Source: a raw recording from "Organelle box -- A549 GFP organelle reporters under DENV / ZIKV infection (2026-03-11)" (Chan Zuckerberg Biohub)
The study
Live A549 human lung adenocarcinoma cells, each well carrying one GFP-tagged organelle marker, were imaged in 3D on a spinning-disk confocal in two uninfected wells, a dengue-virus well and a Zika-virus well. The aim was a broad image collection across markers and conditions.

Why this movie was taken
It is one of nine fields with this marker from dengue well C4, not chosen for what it shows; fields of one well may overlap and are not independent replicates. Left: GFP-tagged RPL36, a ribosome marker, as a maximum projection that may not span the cells' whole depth; gamma 0.7, fixed contrast, and the brightest parts can saturate. Right: label-free phase, one plane, reconstructed from brightfield. Scale 0.353 µm per pixel. There are only 4 frames, at 0, 6, 12 and 18 h after the first; filming began a few hours after virus was added, exact delay and dose not given. No channel reports which cells are infected. Cells can move, divide or detach unseen between frames. No correction for bleaching, drift or focus was added.

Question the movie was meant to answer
No specific question is stated; in general, do the distribution and brightness of RPL36-GFP, and the cells' shape and number, change or stay the same over 18 h in a dengue-exposed well, compared with uninfected and Zika wells?

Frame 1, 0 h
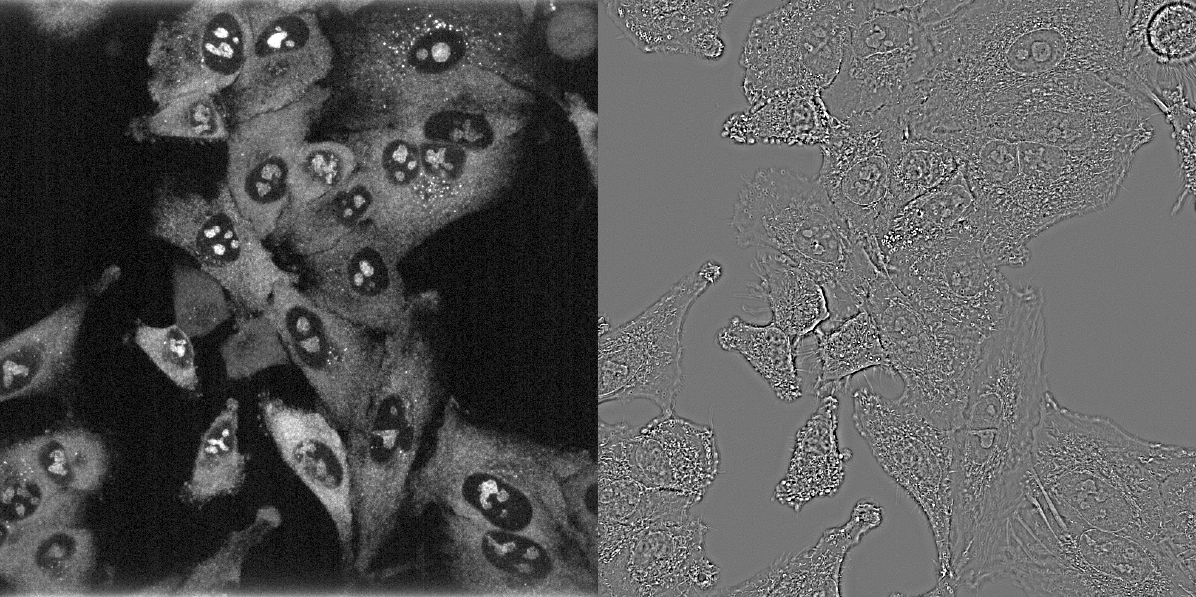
These A549 lung carcinoma cells are running an active ribosome production line, which RPL36-GFP marks at both ends. RPL36, a large-subunit protein, is made in the cytoplasm and imported into the nucleus. It is assembled with ribosomal RNA in nucleoli, then exported in pre-60S particles that mature into translating ribosomes. In nearly every cell here, bright, often lobed nucleoli sit in a dark nucleoplasm, surrounded by a broad cytoplasmic signal. That fits a small pool in transit between large nucleolar and cytoplasmic pools. Some tagged protein may be unassembled: in HeLa cells, ribosomal proteins are imported in excess and the surplus is degraded in the nucleus [PMC1885954].

Dengue's positive-strand RNA genome must be translated by these same ribosomes, largely at the ER, while host translation is repressed in infected cells, A549 included [PMC5225315]. The series can test whether ribosome distribution or cell health shifts, but not which cells are infected.

Most cells are spread and attached, with thin lamellae and clear nuclear boundaries. Two compact neighbours with almost identical, rather low RPL36-GFP have no nucleoli, only a faint hazy gap in each, and retraction fibres at their edges. They are probably sisters that have just divided and not yet rebuilt their nuclei, though stress remains possible. A rounded cell at the edge, evenly filled and also trailing retraction fibres, is more likely mitotic than dying. One large cell, and another with two touching nuclei, carry RPL36-positive puncta beside the nucleus, perhaps lysosomes or aggregates.

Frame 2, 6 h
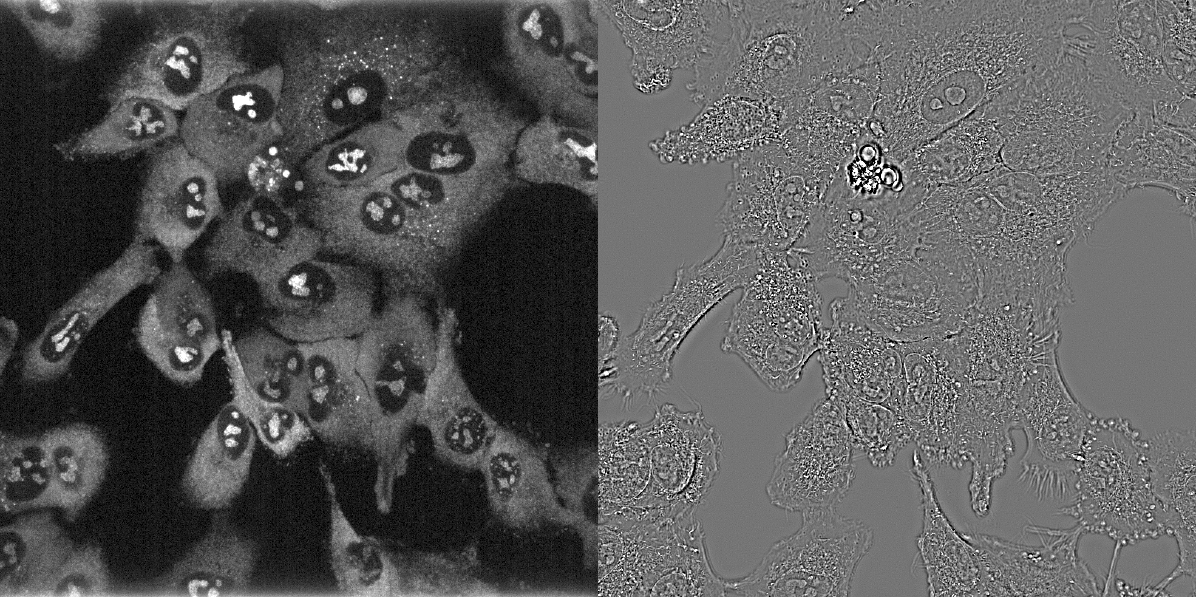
Ribosome production continues through this interval, while the cells around it crawl and reshuffle. Nearly every nucleus still holds RPL36-rich, lobed nucleoli in a dark nucleoplasm, beneath a broad cytoplasmic pool, so there is no field-wide collapse of nucleolar assembly or loss of ribosomes. That does not rule out repressed translation, because existing ribosomes can persist while initiation falls. The cell with the cleft nucleus and wedge-shaped nucleolus is still recognizable, and its neighbours have changed position around it.

One cell in the cluster has probably died by apoptosis: refractile globules in phase coincide with compact RPL36-GFP fragments. Dengue could be the cause, but sporadic death also occurs in uninfected cultures.

Two adjacent nuclei near the lower edge carry many small nucleolar bodies, perhaps daughters whose nucleoli have not yet fused after mitosis; nucleolar stress is an alternative. No cell now shows the earlier nucleolus-free pattern. Two cells of similarly low RPL36-GFP lie near where the pair was, one of them overlapping the same bright neighbour, and both now contain nucleoli. They are probably the pair after rebuilding their nuclei, although six hours is too long a gap to be sure.

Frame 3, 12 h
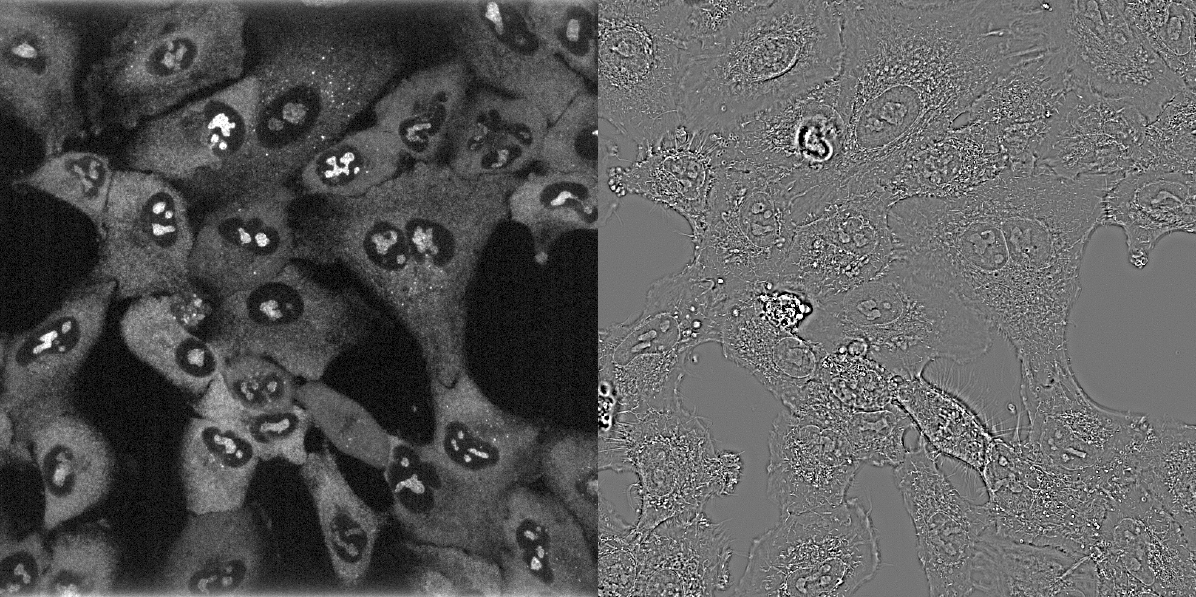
Most cells keep their ribosome-making machinery intact. RPL36-GFP still fills lobed nucleoli in dark nucleoplasm, above a broad cytoplasmic pool, and several recognizable nuclei keep their nucleolar pattern despite cell movement. Dengue, where present, has not caused field-wide nucleolar collapse, though translation itself remains unmeasured.

One compact, spindle-shaped cell low in the cluster is probably at metaphase. Its nucleoli and nuclear boundary are gone and RPL36-GFP is even, except for a short dark bar across the middle, at right angles to the long axis, where condensed chromosomes would exclude ribosomes. Retraction fibres fan from its edges, as in a cell drawing in to divide. It is more elongated than a typical mitotic cell, and without a DNA marker the stage is inferred. Its compact neighbour keeps several dim nucleoli in a weakly cleared nucleus, more like an interphase cell overlapped by cytoplasm.

The multi-nucleolar pattern near the lower edge is no longer evident, consistent with nucleolar fusion after mitosis, but those cells cannot be traced securely.

RPL36-positive apoptotic debris now lies lower in the cluster, exactly where a dim cell overlapped a brighter one at 6 h; only the bright cell's nucleus remains. The dim cell has probably died, a second death. The earlier corpse may be the refractile body that now sits over a cell with normal-looking nucleoli near its old site, either resting on it or engulfed.

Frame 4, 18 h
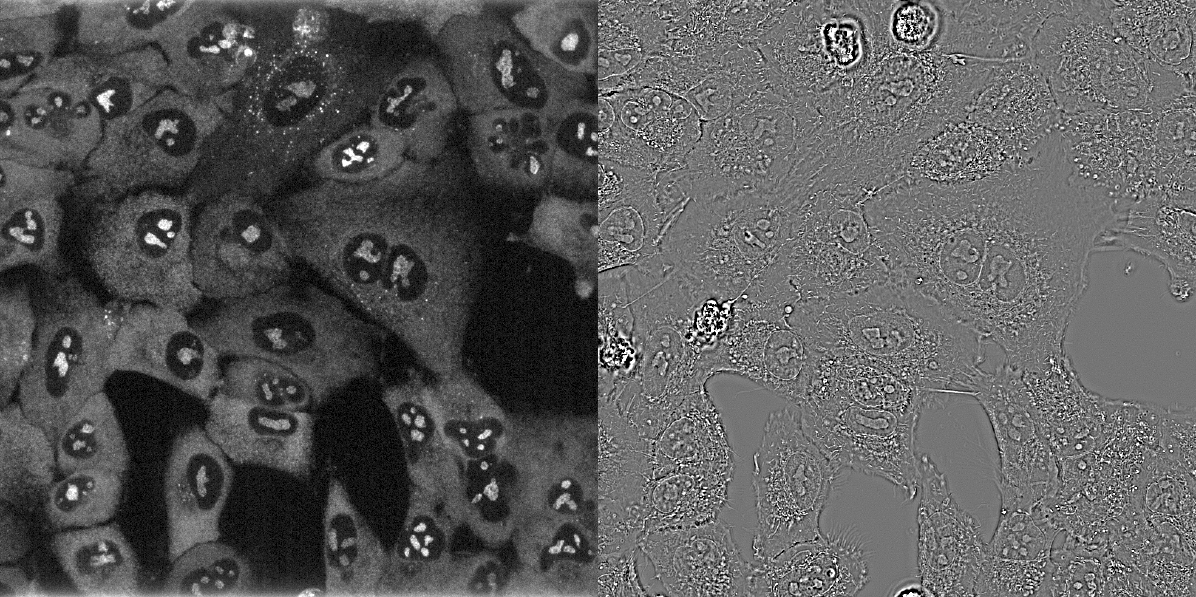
The culture ends the series still making ribosomes and probably still dividing. Several recognizable cells keep their nucleolar pattern, including one with three nucleoli whose nucleus has turned. The spindle-shaped cell that was probably at metaphase is gone, and two nuclei with four or five small, bright nucleoli each lie beside its former position, about 40 µm apart; they may be its daughters. Two small nuclei also sit where one cell lay at lower left. Both changes fit division followed by nucleolar reassembly, though migration could contribute. The spindle cell's compact neighbour keeps its several dim nucleoli, so it was not entering mitosis.

The large cell that has carried RPL36-GFP puncta from the start still has them, now concentrated in a ring around its nucleus, while its diffuse cytoplasmic signal has fallen by about 40% since 0 h. Spreading and thinning could account for much of that; the puncta may be lysosomal material or aggregates.

Death continues at a low level. A rounded, refractile cell above the punctate one has speckled RPL36-GFP and coarse contents, unlike the smooth fill of a mitotic cell, so it is probably dying. Beside it, bright RPL36-positive globules and a refractile body lie over another cell's nucleus, probably a corpse on or inside that cell. The older debris lower down retains few puncta, consistent with degradation or dispersal.

Dengue, where present, has caused no field-wide ribosome redistribution; infection and translation remain unmeasured.

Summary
RPL36 is imported into the nucleus, built into pre-60S particles in nucleoli, and exported to cytoplasmic ribosomes. From 0 to 18 h, most of these A549 cells keep this pattern: bright nucleoli, dark nucleoplasm and a broad cytoplasmic pool. This suggests continuing ribosome assembly, although the images do not measure its rate or translation.

The cells crawl and fill much of the open space: RPL36-GFP covers about 62% of the field at 0 h and 82% at 18 h. Visible nuclei rise from about 25 to nearly 40, counting those cut by the edge, through division, migration into view or both. A compact pair without nucleoli at 0 h, a probable metaphase cell at 12 h, and nuclei with many small nucleoli at 6 and 18 h fit stages around mitosis, though no division was caught from start to finish.

One cell had probably died by 6 h. A second, dim cell was probably replaced by debris by 12 h, and by 18 h another rounded cell looks to be dying.

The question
The movie answers this partly. All four frames show that nucleolar and cytoplasmic RPL36-GFP stays similarly distributed in most cells, with no field-wide loss. Median signal within cells falls by about 15% over 18 h. Two uninfected fields, from different wells, fell by about 0 and 20%, so this cannot be separated from bleaching, focus or thinning as cells spread.

Most cells stay spread and attached. Uninfected fields also fill in (51 to 87% and 50 to 67% covered) and contain retracted cells without nucleoli, occasional debris and irregular nuclei. A Zika field keeps the same general RPL36 pattern. There is no widespread cytopathic effect here.

The movie cannot attribute anything to dengue or exclude an effect in a minority of infected cells. Infection is unmarked, and the comparison covers only a few fields. In A549 cells dengue lowers the share of ribosomes on polysomes [PMC5225315], a change that RPL36's location need not reveal.

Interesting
1. The spindle-shaped cell at 12 h has even RPL36-GFP crossed by a short dark bar, with retraction fibres along its edges, so it is probably at metaphase despite not being round. Confidence is moderate to high. The compact pair at 0 h has equal signal and faint hazy gaps, perhaps sisters rebuilding nuclei; by 6 h two similarly dim cells with nucleoli lie nearby. Confidence is low to moderate. Imaging every few minutes with DNA and lamin markers would decide.

2. A large cell near the centre keeps two touching nuclei from 0 to 18 h, suggesting failed cytokinesis or fusion before filming. At upper right, a nucleus looks divided into lobes or compartments at 12 and 18 h, perhaps after faulty mitosis; vacuoles could mimic some of them. An uninfected well has both a similar two-nucleus cell and, in another well, a lobed nucleus, so neither needs dengue. Confidence is moderate to high for the first and low to moderate for the second. DNA and membrane labels would test both.

3. The large punctate cell carries its puncta at every time point, fewest and dimmest at 12 h and ringing the nucleus at 18 h, while its diffuse signal falls by about 40%. An uninfected large cell also has perinuclear puncta. Lysosomal turnover of ribosomes, aggregation or debris uptake could explain them. Confidence is low. LAMP1 and LC3 labelling, lysosomal inhibition and viral-antigen staining would help.

